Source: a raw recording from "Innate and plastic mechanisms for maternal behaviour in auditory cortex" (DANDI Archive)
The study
The authors image calcium in excitatory or inhibitory neurons of the auditory cortex of female mice while playing pure tones, recorded pup distress calls, or calls morphed to be faster or slower. They ask how much of the cortex's sensitivity to pup calls is innate and how experience with pups and oxytocin shape it.

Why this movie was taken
It is a baseline recording from mouse NV57 (C57BL/6), a pup-naive virgin female, before co-housing with a mother and litter. Prototypical pup calls, those with the most common interval between syllables, were played; sound times are not stored. In vivo two-photon imaging of a calcium indicator (not named) in excitatory neurons; a cell brightens as calcium rises with firing. One grey panel, about 3.9 frames per second, 232 frames, 0 to 59.14 s of the clip, an excerpt (raw frames 56-289 of 1220). A 3-frame running mean (0.8 s) and slight spatial smoothing blur fast events. Fixed contrast, gamma 0.7; no correction for motion or bleaching. The scale is not recorded; the picture may be rotated or mirrored.

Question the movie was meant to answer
Do excitatory neurons in the auditory cortex of a pup-naive female change in calcium signal while prototypical pup calls are played, and if so, which cells and when?

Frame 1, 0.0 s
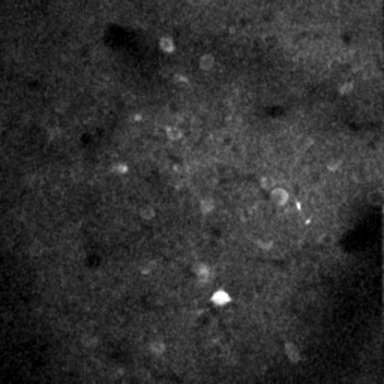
Excitatory neurons of the auditory cortex sit here in a mesh of their own dendrites and axons, which gives the diffuse glow between cell bodies. Sound reaches them through thalamic and cortical synapses; when a neuron spikes, calcium enters through voltage-gated channels, binds the indicator and brightens the cell, then is pumped out over a second or so. The test is whether prototypical pup calls drive such transients in a female who has never cared for pups, and in which cells; in other cortical recordings, responses are often sparse and vary from trial to trial.

At this moment most labelled somata are dim, consistent with low firing, though one frame cannot separate resting calcium from indicator level. Several, including the round cell near the two bright specks, appear as rings because the indicator fills the cytoplasm and is largely kept out of the nucleus. One soma is far brighter and filled throughout, without a dark nucleus: it may be firing strongly, or be an overexpressing or unhealthy cell whose indicator has entered the nucleus. The two specks are probably pieces of process or autofluorescent granules. The dark patches, largest at one edge, are probably blood vessels or their shadows, where no labelled neurons can be seen.

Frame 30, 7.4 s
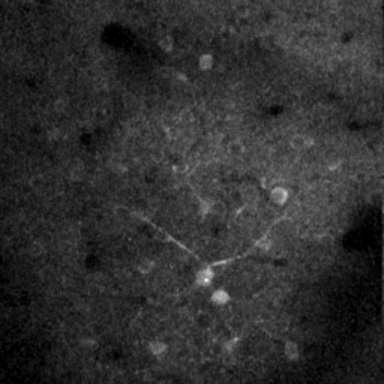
Individual neurons fire at different times rather than together. Between 1.5 and 2.3 s one soma near the vessel jumps from a faint ring to about five times its resting level, probably after a burst of spikes. Its signal halves by 3.6 s but stays raised for several seconds more, through slow clearance or further spiking. The soma closest to the large vessel is bright over the same seconds and fades by about 7 s. The very bright soma fades too, so it was probably caught after firing, which weakens the unhealthy-cell reading.

From 6.7 to 7.4 s the very bright soma's neighbour rises to more than twice its earlier level, with two long dendrites absent at 6.1 s, and a branched neuron beyond the bright soma brightens with it. The vessels and the round cell hold their outlines, so calcium is the likely cause: spikes spreading back from the soma, or dendritic calcium spikes, could fill the branches. The paired specks vanish and partly return by 6.1 s in this same steady plane, so they are more likely an active process than fixed granules. Without sound times, none of this can be assigned to the calls.

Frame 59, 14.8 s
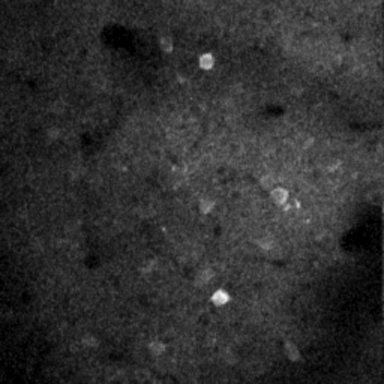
Three excitatory neurons probably fire again within about half a second of one another while most labelled neighbours stay near rest. The soma near the vessel is a faint ring by 11-13 s, then climbs to about four times rest by 14.1 s; the low point between its two flares points to separate bouts of spiking about 12 s apart. The very bright soma bottoms out near 10.5 s, rises by 11.5 s, dips, and peaks again near 14.6 s, while the soma closest to the large vessel shows a smaller rise at 14.3 s. Calcium that recovers this way further weakens the unhealthy-cell reading. The overlap may reflect a shared sound-driven or internal input, or chance.

The neighbour that flared at 7.4 s loses half its rise by 9.0 s, and its dendrites fade first, as expected because thin branches clear calcium faster than somata. A weak shared event follows at 10.0-10.2 s: the mesh brightens by 5-9% across the field and a small body against the round cell flares. The paired specks flicker several times, near 8.4, 11.3 and 14.3 s, while the tissue stays still, so they look like an independently active process.

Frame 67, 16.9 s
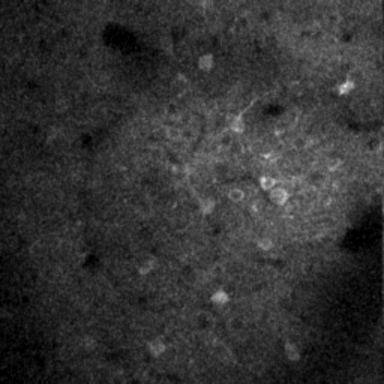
A cluster of excitatory neurons, largely silent until now, fires nearly together, the first strong shared activity. At 16.4 s its cells are at rest; by 16.6 s they are all rising, and by 16.9 s the small soma touching the round cell is a clear ring, an oval ring has appeared nearby, a soma toward the edge has more than tripled, and another soma shows a long dendrite. The mesh around the cluster is about 25% brighter by 16.9 s, as expected if many axons and dendrites carry calcium at once, but only 5-7% brighter in the regions farthest away. A common input, perhaps a call, could recruit such a group, but sound times are missing.

A focus shift is a poor explanation. The tissue barely moves, the vessels keep their outlines, and the round cell stays nearly constant while cells on either side of it brighten.

The two earlier active somata keep dimming from their peaks near 14 s, and the paired specks fade by 15.6 s. In this steady plane that looks like calcium being cleared.

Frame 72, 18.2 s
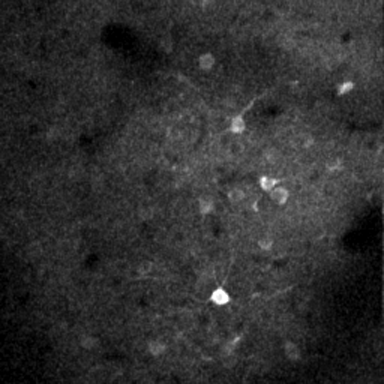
The cluster's shared activity subsides while another neuron, well away from it, probably fires a strong burst. This is the very bright soma of the opening frames, which had faded to its lowest calcium in several seconds. It barely changes until 17.4 s, brightens by 17.9 s and flares to more than twice that level at 18.2 s, with two thin dendrites leaving one pole. Its dendrites may be loaded by back-propagating spikes. A second soma beyond it, with nearby processes, rises in step from 17.9 s, so the two may share a local input. The vessels and the round cell stay as they were, so a real calcium rise is likely.

Within the cluster, the mesh peaks at 17.2 s, about a third above rest, and is nearly back by 18.2 s, as if a brief common input has ended. The somata lag it: the small soma touching the round cell peaks near 17.7 s and stays bright, the oval ring begins to fade, and the neuron with the long dendrite keeps a bright soma while much of its dendrite dims from 17.9 s, consistent with faster clearance in thin branches. The new flare starts over a second after the cluster, so a shared drive, such as a call, remains a guess.

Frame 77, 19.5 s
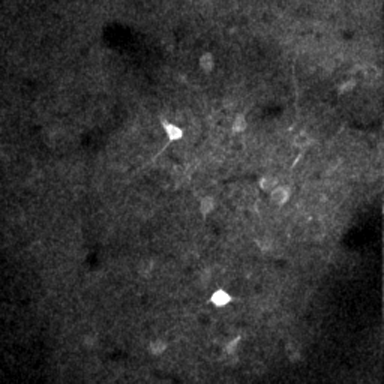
Another excitatory neuron fires a strong burst about a second after the last one, and calcium begins to rise across the whole field with it. Its soma is barely discernible until 18.9 s; by 19.2 s it is a bright ring with a thick dendrite at one pole and a thin process at the other, and by 19.5 s it is about four times its resting level. At 19.5 s the mesh is 12-18% above rest in every part of the field, and a neuron above the paired specks, with process fragments beside it, and a distant ring start to brighten. This looks like a broad input reaching many cells, unlike the cluster's local bout. The round cell holds steady and the tissue moves little, so focus is an unlikely cause.

The neuron that flared at 18.2 s brightens further by 18.4 s and stays at the display ceiling, which hides any decay. Its dendrites fade from 18.9 s, as thin branches clear calcium faster than somata. The second soma that rose with it peaks near 18.9 s.

The small soma touching the round cell falls back toward a ring, and the neuron with the long dendrite also dims, consistent with recovery after firing.

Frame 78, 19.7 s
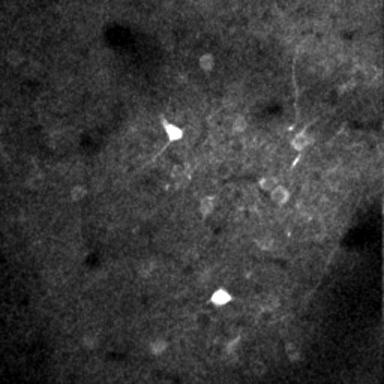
Calcium climbs across the whole field, with the mesh now 22-31% above rest in every region, the broadest activity so far. The neuron that began firing at 19.2 s is at its peak. Its soma goes from a bright ring with a slightly dimmer nucleus to uniformly at the display ceiling, while the process at each pole stays visible. Indicator is unlikely to enter the nucleus in a quarter of a second, so display saturation, with perhaps some nuclear calcium rise, probably hides it. A filled soma is therefore weak evidence of ill health. The three-frame averaging stretches the rise, so one short burst could explain it. The neuron that flared at 18.2 s remains at the ceiling, so its decay cannot be read.

Other neurons are recruited at the same moment: the soma above the paired specks becomes a ring with a branch at about twice its resting level, and a distant ring and several thin processes light up far from the cluster. Firing in many cells, with calcium in their axons and dendrites, explains this better than focus, because the round cell barely changes and the tissue moves little. The neuron with the long dendrite keeps dimming, consistent with clearance after its own earlier burst.

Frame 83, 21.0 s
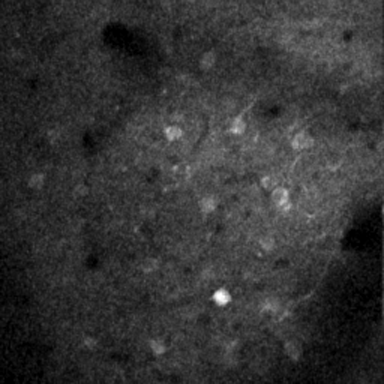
The field-wide calcium rise peaks at 20.0 s, the largest shared event so far, and then clears. The mesh reaches 27-37% above rest in every region and is down to 14-20% by 21.0 s, a fast rise and slower fall typical of calcium. Several neurons peak with it: the soma above the paired specks reaches about three times rest at 20.2 s, and a distant ring about three and a half times at 20.0 s. A broad input, such as a sound or a change in arousal, could do this. The round cell stays nearly constant and the tissue shifts little, so the plane may move slightly but does not explain the rise.

The neuron that began firing at 19.2 s has probably stopped: it leaves the display ceiling by about 20.2 s and is a modest, uneven disc by 21.0 s. Both of its processes are lost first, as expected of thin branches. The neuron that flared at 18.2 s stays bright and only just drops below the ceiling by 21.0 s, suggesting a larger load or continued spiking.

The neuron with the long dendrite brightens modestly again by 21.0 s, and a small body flares against the round cell, where one flared at 10.2 s.

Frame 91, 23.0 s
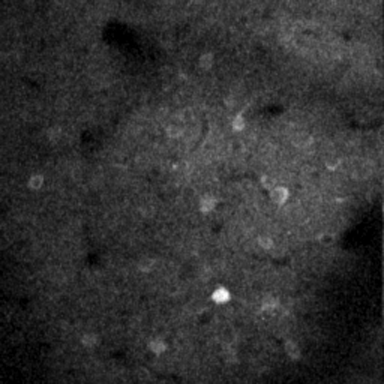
Most of the cortex returns toward low calcium, apart from a weak rise of the mesh near 22.5 s, and the filled soma that flared at 18.2 s is the main exception. It holds near the display ceiling, even regaining it by about 22.0 s after its slight dip, well over 3 s after onset. Because single bursts usually clear sooner, it is probably still spiking, though slow clearance could also hold it up.

Above the paired specks, the soma that peaked at 20.2 s fades to a faint ring by 22.8 s, as expected when calcium is cleared after firing. The small body against the round cell halves by about 22.0 s while the round cell stays bright, so it is probably a separate active cell or process. The neuron with the slender dendrite stays at about twice rest throughout, so its calcium has not cleared since the cluster fired at 16.9 s.

A distant soma, dim until about 20 s, becomes a clear ring and is brightest near 22.5 s, perhaps through sustained firing. The vessels keep close to their usual outlines until about 22.8 s, when the tissue starts to slip sideways, so only the last frames are open to refocusing.

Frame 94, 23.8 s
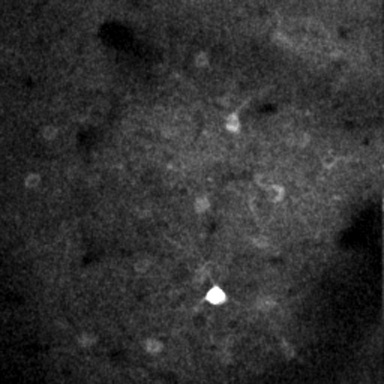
The neuron that flared at 18.2 s still carries a high calcium load and may have fired again, but tissue movement explains at least part of its renewed brightness. Its soma goes from mottled and just under the display ceiling at 23.0 s to fully saturated by 23.6 s. By 23.8 s it has an angular outline with thin processes at two corners, as expected when the imaging plane reaches the level where dendrites leave the cell body. Those branches could also be filling with calcium from back-propagating spikes.

Over the same interval the cells and vessels slide sideways together, the round cell thins to a crescent, and a curved process emerges beside it. A soma with a slender dendrite, beside a small vessel, brightens as more of its branch appears, so its firing is equally uncertain. Most other somata stay dim, with no shared response. This shift strengthens refocusing as an explanation for the long plateau, so I leaned too far toward continued spiking at 23.0 s.

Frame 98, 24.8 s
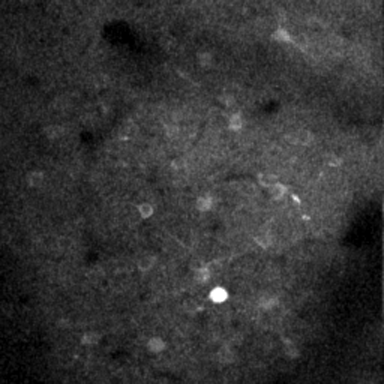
The neuron that flared at 18.2 s still holds high calcium 6.6 s after onset, while the imaging plane moves off the level where its dendrites leave the soma. Its angular outline rounds up and its thin processes fade to a remnant by 24.8 s, yet it stays at the display ceiling. Refocusing alone therefore explains the plateau poorly, and slow clearance or continued spiking regains weight, though saturation hides which.

The tissue is sliding back from its displaced position, and the round cell's outline stays broken, so focus is genuinely disturbed here. The soma beside the small vessel dims and loses its slender dendrite over this time, through clearance or refocusing. The paired specks return from 24.3 s, but they have flickered like this in a steady plane and say little about focus.

Between 24.6 and 24.8 s, three well-separated neurons brighten abruptly: a ring with a short process, a soma on the far side of the field, and the soma next to the saturated cell, which regrows the long process seen at 7.4 s. The mesh rises too, most around the saturated cell, by about a fifth. Together these suggest a new round of firing, although the moving plane could exaggerate it.

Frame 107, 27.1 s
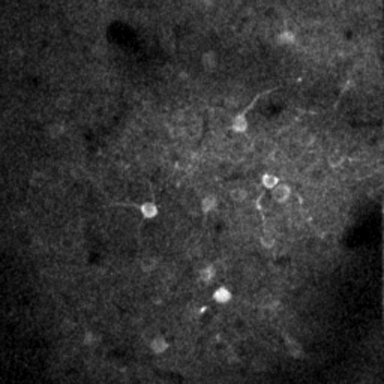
Two rounds of shared firing follow each other, the first around the saturated neuron and the second in the cluster. Near 25.3 s the neuron beside the saturated cell reaches about three times rest with both long dendrites lit, stronger than at 7.4 s, and the far soma that appeared at 24.8 s peaks at about three times rest by 25.9 s. The mesh rises 14-27%, most around the first of these. The tissue is still shifting at 25.3 s, but both somata stay bright and decay smoothly after it settles by 25.9 s, so firing is likely. The ring neuron gives a smaller, briefer rise at the same time.

Between 26.6 and 27.1 s, about 10 s after the shared activity at 16.9 s, the small soma touching the round cell doubles, the soma with the long dendrite flares, the oval ring and the soma toward the edge rise, and the ring neuron climbs steeply with thin dendrites. The round cell does not brighten with them, so rising calcium is likely. Recruitment of the same cells strengthens the case for a common input, possibly a call, but internal activity fits equally.

The saturated neuron drops below the ceiling by 27.1 s, consistent with slow clearance.

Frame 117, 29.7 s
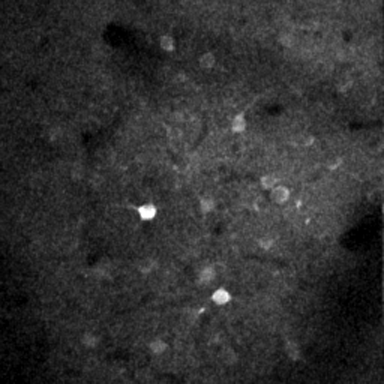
The cluster's second shared bout peaks and ends within about 2 s, while the ring-shaped neuron away from it goes on accumulating calcium. At 27.6 s the small soma touching the round cell, the process curving below it, the oval ring nearby and the neuron with the long dendrite are all near two to three and a half times rest, and the surrounding mesh is about a fifth brighter. The oval ring has lost about half its rise by 28.4 s, and by 29.7 s the small soma is only a faint outline. Brief common input followed by calcium clearance fits well, because the round cell stays visible and the tissue is nearly back in place.

The ring neuron rises to the display ceiling by 28.4 s, its dark nucleus lost to saturation, and stays there, so extra spiking after the cluster stops is likely. Its dendrites stand out most at 28.4 s, then fade before the soma does.

Other neurons fire about a second after the cluster: near 28.4 s the soma beside the large vessel emerges at more than twice rest, and the neuron beside the once-saturated cell flares a second time with one dendrite. The delay argues for activity relayed or arising separately. The once-saturated neuron itself begins to brighten again by 29.7 s.

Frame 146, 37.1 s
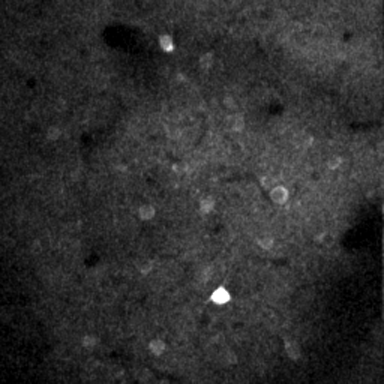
The neuron that flared at 18.2 s fires again, twice. It brightens to a brief peak at 30.2 s, fades through 33.3 s, then jumps to the display ceiling by 33.8 s with thin dendrites at its upper pole, and it stays there to 37.1 s. The round cell and the vessels do not change with it, so focus is a poor explanation. Saturation hides whether the long plateau is one burst or several.

The ring neuron meanwhile stops firing and clears its calcium, dropping from the ceiling at 29.7 s to a faint disc by 32.3-33.3 s.

A small shared event comes at 31.0-31.5 s. The small soma touching the round cell doubles, the neuron with the long dendrite and the soma beside the large vessel rise, the paired specks and a curved process sharpen, and the mesh gains about 10%. The plane is steady, so this is probably firing; the oval ring takes no part, so only some of the cluster is recruited.

The soma beside the large vessel is nearly at rest by 33.3-34.6 s and flares to over four times rest at 36.6 s, probably a separate burst. These staggered times fit independent firing alongside the weak shared event, and none can be tied to a call.

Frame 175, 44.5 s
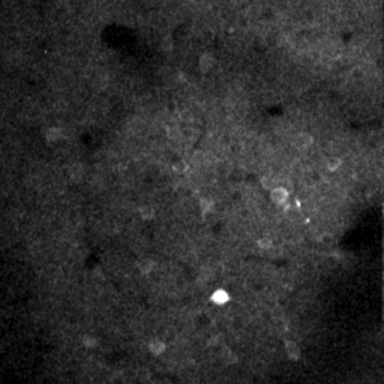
Part of the cluster fires together again, but weakly. Near 38.1-38.4 s the small soma touching the round cell rises by about a third, the soma with the slender dendrite and the soma toward the edge brighten, the nearby mesh gains about 10%, and a small body against the round cell's opposite side flares to nearly four times rest. The ring neuron brightens just before. The oval ring does not respond. The tissue stays still and the round cell is still visible, so this is probably firing. Bouts near 16.9, 27.1 and 38.1 s could reflect a repeated sound or a slow internal rhythm, but shared events also occur between them, at 31.0 s and again at 42.5 s, when the small body and the mesh rise together once more.

The soma beside the large vessel fades from 36.6 s and is almost gone by 41.0 s, as expected of calcium clearance after a burst.

The neuron that flared at 18.2 s drops below the ceiling by about 40.5 s, then rises again from 42.0 s and is back at it by 42.5 s, probably after renewed spiking. The paired specks also return, peaking at 43.3 s; with the plane steady, this is likely their own activity.

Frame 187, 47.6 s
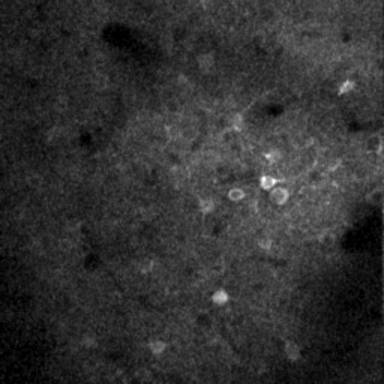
The cluster fires together again, with its most abrupt onset so far. At 47.1 s its cells are at rest; by 47.6 s the small soma touching the round cell is bright with a short process, the oval ring has more than doubled, and a soma just above, the soma with a long dendrite beside a small vessel, and the soma toward the edge have all risen. The mesh near the cluster is 18% brighter while the mesh elsewhere gains only about 5%, so the activity is local. The round cell barely changes and the tissue does not move, so near-synchronous calcium entry is much likelier than a focus shift.

The strong bouts near 16.9, 27.1 and 47.6 s recruit the same cells, and the weak one at 38.1 s falls between them at the same spacing of about 10 s. That favours a repeated input, perhaps a call, but a slow internal rhythm fits too.

The neuron that flared at 18.2 s does not join: it leaves the ceiling around 46 s and keeps fading, as expected of calcium clearance without new spiking.

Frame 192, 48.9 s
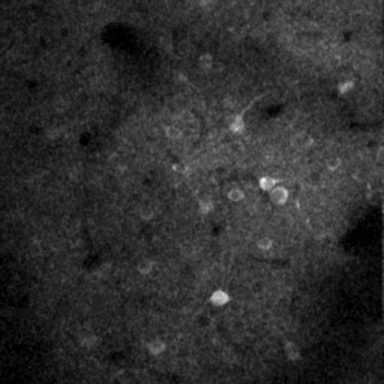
The cluster's fourth shared bout peaks within about half a second, then clears at different rates in different cells. The mesh, about a quarter above rest, and the soma above the small soma are brightest near 47.9 s and already dimming by 48.1 s. The oval ring reaches over three times rest at 48.1 s and has lost more than half of that rise by 48.9 s, while the small soma touching the round cell and the neuron with the long dendrite beside a small vessel peak near 48.1-48.4 s and take about 0.3-0.5 s longer to fall by half. Brief common input fits, with thin processes losing calcium faster than somata and some cells probably spiking longer. The round cell and the vessels are steady throughout, so the fading is calcium clearance rather than a change of plane.

The neuron that flared at 18.2 s brightens again at 48.9 s, with faint processes above it, after reaching a low point at 48.4 s. This is probably the start of another burst, beginning about a second after the cluster's peak.

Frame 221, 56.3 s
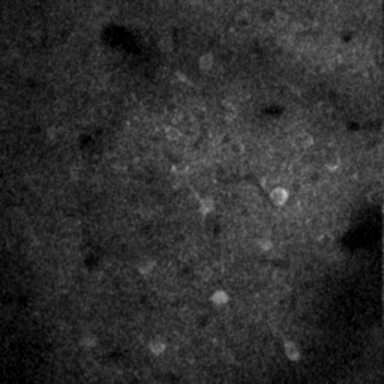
The cluster stops firing together and clears its calcium, and most of the labelled neurons go quiet. The oval ring and the neuron with the long dendrite are nearly back to rest by 50.2 s. The small soma touching the round cell falls to a ring by 50.2 s and to a faint arc by 53.8-56.3 s. The round cell and the vessels keep their outlines, so these losses are clearance.

The neuron that flared at 18.2 s did fire again after the cluster's peak: it reaches nearly twice its earlier low by 49.4 s, stays moderately raised to about 53.8 s, then fades by 56.3 s, again out of step with the cluster. The paired specks flicker near 51 s.

The soma near the vessel that flared at 2.3 and 14.1 s fires a third time, more weakly, doubling at 54.3 s and clearing within about 2 s while its neighbours stay quiet. A soma far from the cluster brightens by about a third, with a thin process, by 56.3 s, perhaps modest firing.

No fifth bout is evident, but at the earlier spacing of about 10 s one would not yet be due, so neither a repeated sound nor an internal rhythm is tested.

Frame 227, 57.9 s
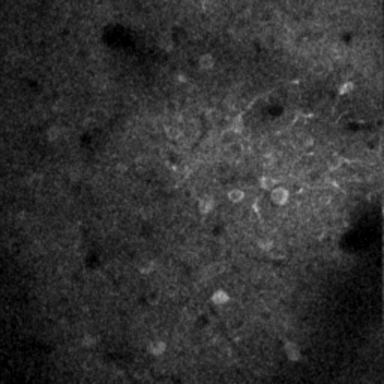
The cluster fires together a fifth time, right when the earlier spacing predicted. Little has changed by 57.3 s; at 57.6 s faint process segments and the oval ring emerge, and by 57.9 s the oval ring and the soma toward the edge have at least doubled. The small soma touching the round cell is only beginning to rise, later than its neighbours this time. Thin processes light up across this region, including one arching past a small vessel, probably dendrites loaded with calcium by spikes or synaptic input. The nearby mesh is 18% brighter, against 3-4% elsewhere. The round cell does not brighten, and the neuron that flared at 18.2 s shows no new flare.

A crescent-shaped soma flattens into a short process by 57.1-57.3 s, so a very slight plane change is possible, but the vessels and the round cell keep their outlines, and focus would not explain so many cells brightening together in one region.

Bouts at about 10 s spacing since 16.9 s, in overlapping cells, strengthen the case for a regularly timed input such as repeated calls; without sound times, an internal rhythm remains possible.

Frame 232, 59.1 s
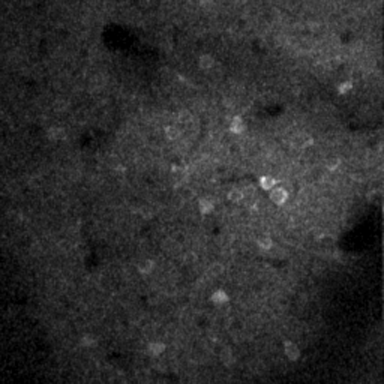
The cluster's fifth bout peaks and starts to clear, with the small soma touching the round cell the last to respond. The oval ring and the branched process below it are brightest by 58.1-58.4 s and much fainter by 59.1 s. The small soma peaks only at 58.6-58.9 s, showing a thin process, and has just begun to dim; in the fourth bout it rose together with the oval ring and merely cleared more slowly. A half-second delay of this kind could mean that its spiking came later or lasted longer after a shared input. The process arching past the small vessel joins the soma beside it, so it is that neuron's dendrite; it fades by 59.1 s while the soma stays visible, as expected of a thin branch. The round cell and the tissue stay steady, so these changes are calcium.

Over the clip, then, a subset of excitatory neurons has fired together about every 10 s since 16.9 s, once only weakly, while others fire independently and one broader event at 20.0 s reached the whole field. Pup calls could drive this, but the missing sound times leave that untested.

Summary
Excitatory neurons of the auditory cortex receive sound through thalamic and cortical synapses. Spiking admits calcium, which brightens the indicator until it is cleared. Most labelled neurons stayed dim, and activity was sparse. A cluster around the round cell fired together near 17, 27.6, 48 and 58 s, with a weak, partial bout at 38 s; each lasted 1-2 s, and the nearby mesh of axons and dendrites rose by 10-34%, while the round cell stayed nearly constant. A broader event peaked at 20.0 s, when the mesh rose 27-37% across the whole field and several further neurons flared. Such mesh signals reflect many axons and dendrites at once (PMC5519560).

Other cells fired on their own schedule: a soma near the vessel at 2.3, 14.1 and 54.3 s, and one very bright neuron before the clip and then around 11.5, 14.6, 18.2, 30.2, 33.8, 42.5 and 49.4 s. Tissue movement was marked only at about 23-27 s; elsewhere the plane was nearly steady, so most brightening was calcium.

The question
Excitatory neurons do change in calcium signal, and the cluster is the best candidate for sound responses: the small soma touching the round cell, the oval ring, the neuron with the long dendrite and the soma toward the edge, at about 17, 27.6, 48 and 58 s. Their bouts are about 10.2 s apart (40 raw frames). In a second baseline recording of this mouse, the same cells brighten together most clearly once and weakly at other times, at the same point of a 40-frame cycle counted from the start of recording. The overall signal of another naive female given prototypical calls, and of an experienced female, favours the same point; a naive female given mixed calls, and this mouse later with morphed calls, do not clearly show it. An internal rhythm would not be expected to keep that timing, so repeated playback is the likely driver. It is still an inference: sound times are missing, there is no silent comparison, and other timed equipment is not excluded. The very bright neuron does not follow this timing.

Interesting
1. The response varies from cycle to cycle. Near 7.2 s, when a bout would be due, the cluster was silent but the very bright neuron's neighbour fired, and at 38 s only part of the cluster joined. In other auditory cortex recordings, repeats of one sound recruit differing ensembles (PMC12685297). I am fairly confident of the timing, less of the cause. Align all 1,220 raw frames to sound times, and record in silence.

2. The event at 20.0 s spread over the whole field about 2.7 s after a cluster bout, with weaker mesh rises at 10.0 and 31.0 s. Arousal or movement, which influence auditory cortex activity (PMC13326863), or a second sound could drive it. Confidence is low. Track running, whiskers and pupil.

3. Cells differ in timing after a shared onset: the oval ring clears before the small soma in the last two bouts, and the small soma starts half a second late in the fifth. Spike number, calcium buffering or inhibition could explain this. Pair faster imaging with targeted electrical recording.

